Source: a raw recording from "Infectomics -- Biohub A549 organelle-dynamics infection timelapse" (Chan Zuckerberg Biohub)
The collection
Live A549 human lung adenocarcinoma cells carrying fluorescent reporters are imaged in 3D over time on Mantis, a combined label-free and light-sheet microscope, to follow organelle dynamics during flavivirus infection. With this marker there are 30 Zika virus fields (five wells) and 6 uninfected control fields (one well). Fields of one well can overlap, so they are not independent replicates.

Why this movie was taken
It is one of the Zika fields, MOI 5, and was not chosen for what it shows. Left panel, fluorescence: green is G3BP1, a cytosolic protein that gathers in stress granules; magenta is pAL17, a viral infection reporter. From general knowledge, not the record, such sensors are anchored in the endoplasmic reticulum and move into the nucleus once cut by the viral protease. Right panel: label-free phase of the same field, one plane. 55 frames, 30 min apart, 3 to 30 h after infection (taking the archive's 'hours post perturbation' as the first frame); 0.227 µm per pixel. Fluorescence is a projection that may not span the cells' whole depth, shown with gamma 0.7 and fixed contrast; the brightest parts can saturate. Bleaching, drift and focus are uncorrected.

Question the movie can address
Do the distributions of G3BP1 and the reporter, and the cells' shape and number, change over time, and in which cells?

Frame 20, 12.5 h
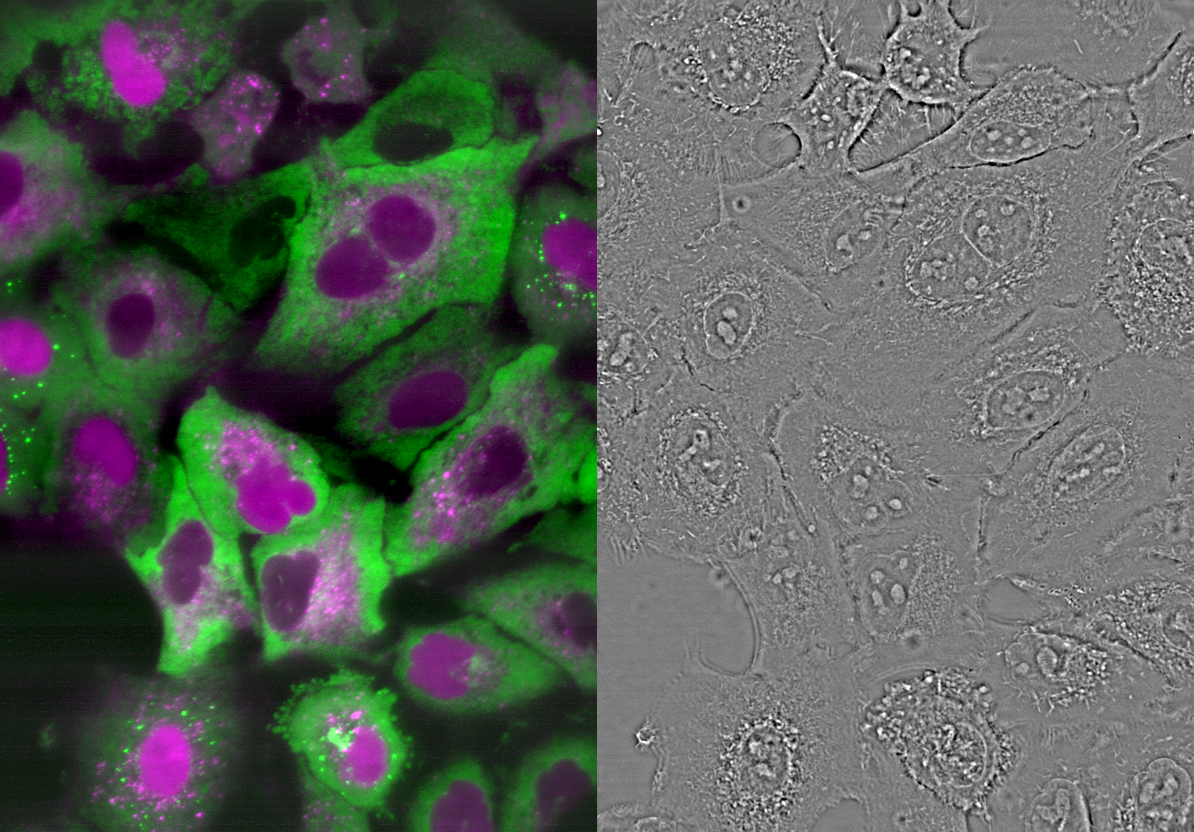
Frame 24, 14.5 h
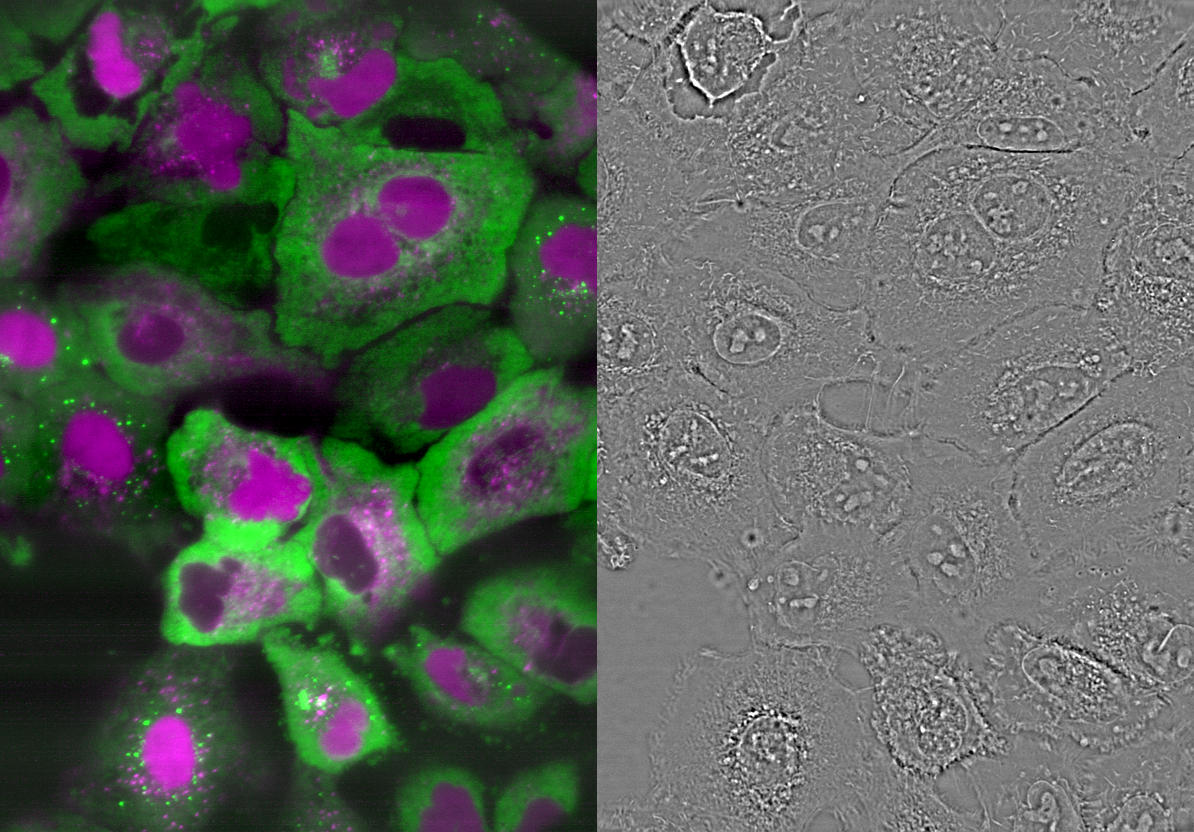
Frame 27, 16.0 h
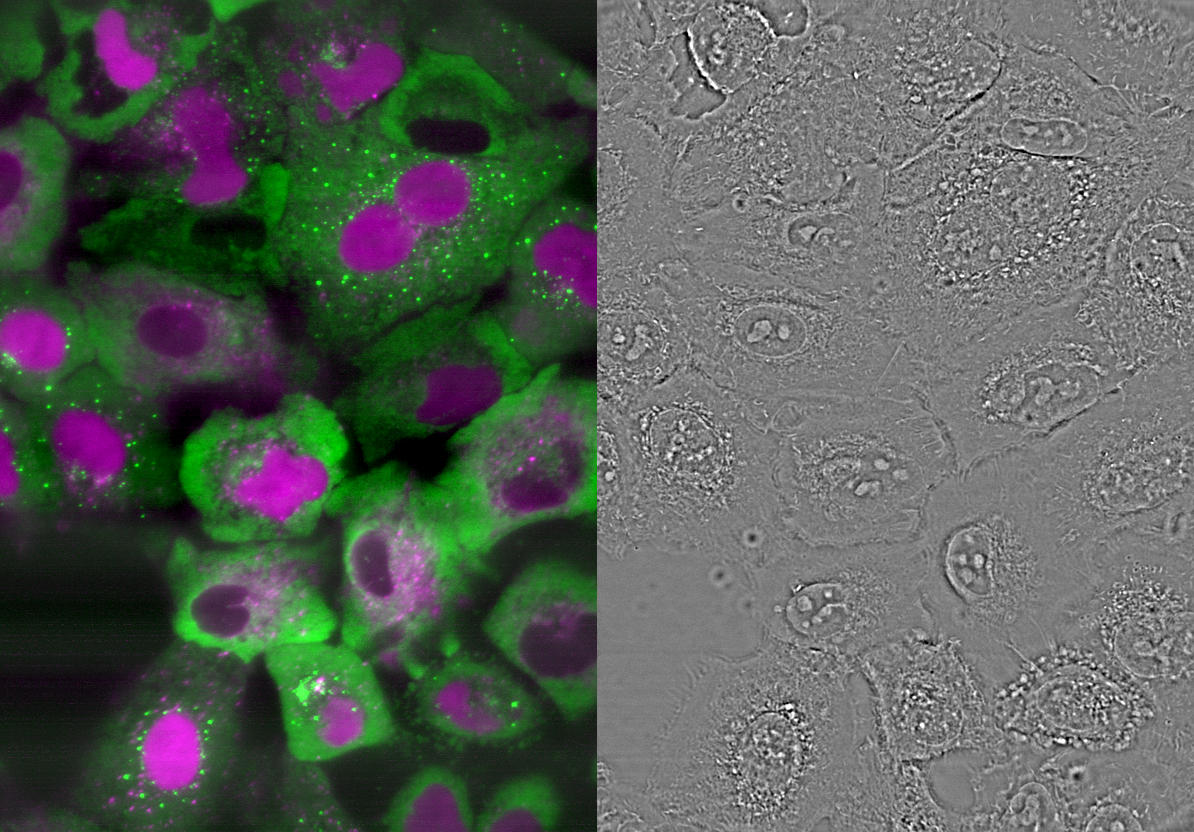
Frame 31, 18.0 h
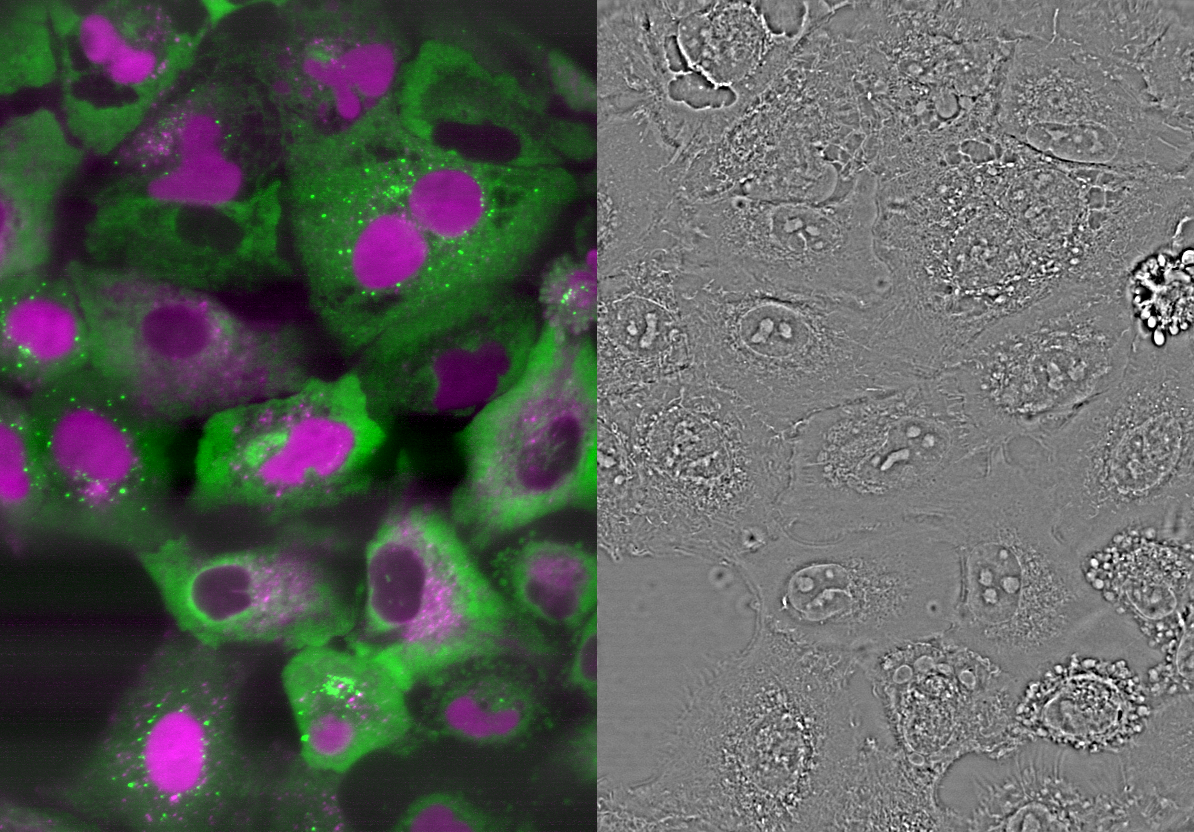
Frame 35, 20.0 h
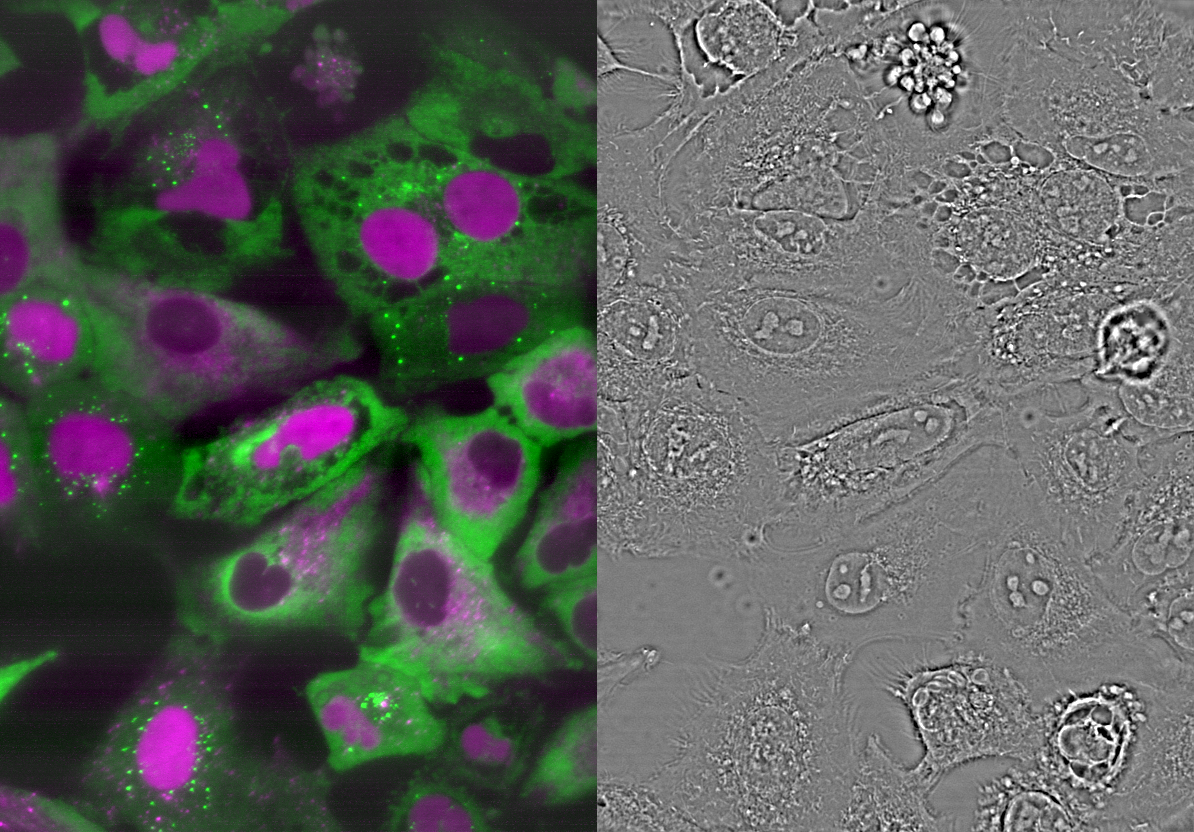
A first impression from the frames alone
Two apparent courses: granules without vacuoles and survival, or granules with vacuoles and collapse. Frames: the isolated cell and the two left cells hold G3BP1 foci for about 16-18 h with very bright nuclei and no large vacuoles, and are still spread at 30 h. The binucleate cell and the partner develop extensive vacuoles within about 2 h of their granules and collapse at 23.5 and 27.5 h. Nuclear pAL17 brightness does not separate the groups: some of the brightest nuclei survive, while the weakly labelled cell below the binucleate one dies. Inference: ER swelling may mark commitment better than either translation arrest or reporter level, and sustained granules might even be protective. The numbers are very small, the upper-left cell is an exception, and the edge cell died without obvious vacuoles.

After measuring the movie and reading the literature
Most infected cells die without visible large vacuoles
In Zika-infected lung cells followed in five fields, 26 of 34 deaths came when no large vacuoles were visible, and cells that had ever shown them died about as often (13 of 21) as cells that never had (21 of 34).

Said first: the comparison was made in reporter-positive cells, because discrete granules were not verified in each one; granule duration could not be measured automatically; and no cause was tested.

The first reader saw two courses in Zika-infected A549 cells, G3BP1 granules without vacuoles and survival, or granules with vacuoles and collapse, and suggested that ER swelling marks commitment to death while lasting granules might protect.

The named cells behave as described. The isolated cell and the two left cells keep granules and are spread at 30 h. The binucleate cell vacuolates from about frame 28-30 and has collapsed at 23.5 h; the lobed-nucleus cell has collapsed at 27.5 h. In the same field the granule-bearing edge cell blebs at 17.5 h without vacuoles, and the upper-left cell carries large vacuoles for about 10 h, loses them and lives.

I followed 55 reporter-positive cells in five Zika movies, one from each well. Of cells that ever had large vacuoles, 13 of 21 died by 30 h; of cells that never did, 21 of 34. Without ten uncertain cells it is 11 of 17 and 17 of 28. Of 34 deaths, 26 came with no large vacuoles visible just before. Against this reading, the death rate while vacuolated was 1.44 times that otherwise (interval 0.64-2.59), higher in three of five fields. A strict split is refuted up to 30 h; a modest rise in risk is not.

Eight of 21 vacuolated cells cleared their vacuoles: five died 1.5-6 h later, three were alive at the end. In A11 vacuoles came and went before granules. Granule protection is untested and open to immortal-time bias. One part of the claim holds: nuclear reporter level did not separate outcomes (AUC 0.54).

Could the imaging produce this? Large clear areas show in both G3BP1 and phase and are absent from the one control opened. But phase is one plane and fluorescence a projection that may miss part of the cell, so small or out-of-plane vacuoles may be missed, and some "never" or "cleared" calls may be wrong. Half-hour sampling can miss a brief vacuolation before death. Scoring was not blind to outcome.

The record reports none of this. The nearest paper opened, PMC5850402, shows over half of reporter-positive A549 cells dying within 16 h of translocation; Zika vacuolation with paraptosis-like death is also known. What remains is vacuole clearance, worth a blinded recount. That the vacuoles are ER is inferred.

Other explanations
1. Vacuolation marks commitment to death. For: M4, M8, A9, B4, E4, E6, E8 and E10 died still vacuolated (8 of 34 deaths; E8 and E10 are neighbours dying together). Against: 8 of 21 vacuolated cells survived and 8 of 21 cleared their vacuoles. As a strict rule refuted to 30 h; as a modest risk factor about 0.2.
2. Sustained granules protect. For: M6, M7, M9, A10 and B8 keep granules for many hours and live. Against: M5, D14, D12 and A12 held granules for hours and died. Long granule duration requires survival (immortal-time bias). Granule duration was not measured across cells, so this is untested; about 0.05.
3. Viral load decides. Nuclear reporter level does not separate outcomes (AUC 0.54), but its expression differs between cells, so load itself is untested. About 0.1.
4. Imaging artefact. Clear areas are dark in G3BP1 and rimmed in phase, and absent from the control opened. Under 0.03 for large vacuoles and blebbing; about 0.15 that some clearances are vacuoles leaving the phase plane.
The explanations overlap and are not a partition.

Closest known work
Nearest opened: PMC5850402 (passages read): A549 cells with a nuclear-translocating Zika protease reporter, live imaging; more than 50% died within 16 h of translocation, about 80% by 40 h, very few with nuclear signal survived imaging. Same cell line, kind of reporter and per-cell death timing; the passages read do not mention granules or vacuoles.
PMC9555206 (passages read): Zika-induced vacuoles in neural progenitors, citing massive ER-derived vacuolation with paraptosis-like death in HeLa cells, fibroblasts and astrocytes. PMC8835863 (passages read) lists Monel et al. 2017, EMBO J, on this; the original was not opened. No per-cell comparison of outcome in what I read.
PMC6613768 (passages read): Zika disrupts arsenite-induced stress granules and G3BP1 co-localises with dsRNA; fixed-cell staining, not cell fate in what I read.
PMC7697661 and PMC7349056 (abstract openings only): vacuoles and TRAIL-mediated apoptosis in progenitors; RIG-I and protection from death in A549.
Left as possibly new: clearing of vacuoles in single living cells.

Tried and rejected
Tests the claim needs. (a) Death by vacuole status: run, no clear difference. (b) Restriction to cells with verified discrete granules, and granule duration as a predictor: not run; the foci counter failed its control (510-711 spots per uninfected field, 296-601 in the Zika field). (c) All 30 Zika fields, clustered by well: not possible; five wells, one field each. (d) PKR or G3BP1/2 knockout: not testable here.
An automatic phase-rim score agreed only moderately with the eye (AUC 0.77), is inflated by neighbours, and did not predict death (0.49); weak support only. The shift estimate for the control gave an implausible jump and is not used. A7, B1, B6, B7, B9, B12, D1, D2, D17 and E12 were left out of the tally for failed tracking, edge position or cell-in-cell geometry; some of these (B7, B9) were vacuolated for long and may have died late, which could raise the vacuolated share. The fine check of uncertain cells returned no pictures, hence the strict subset.

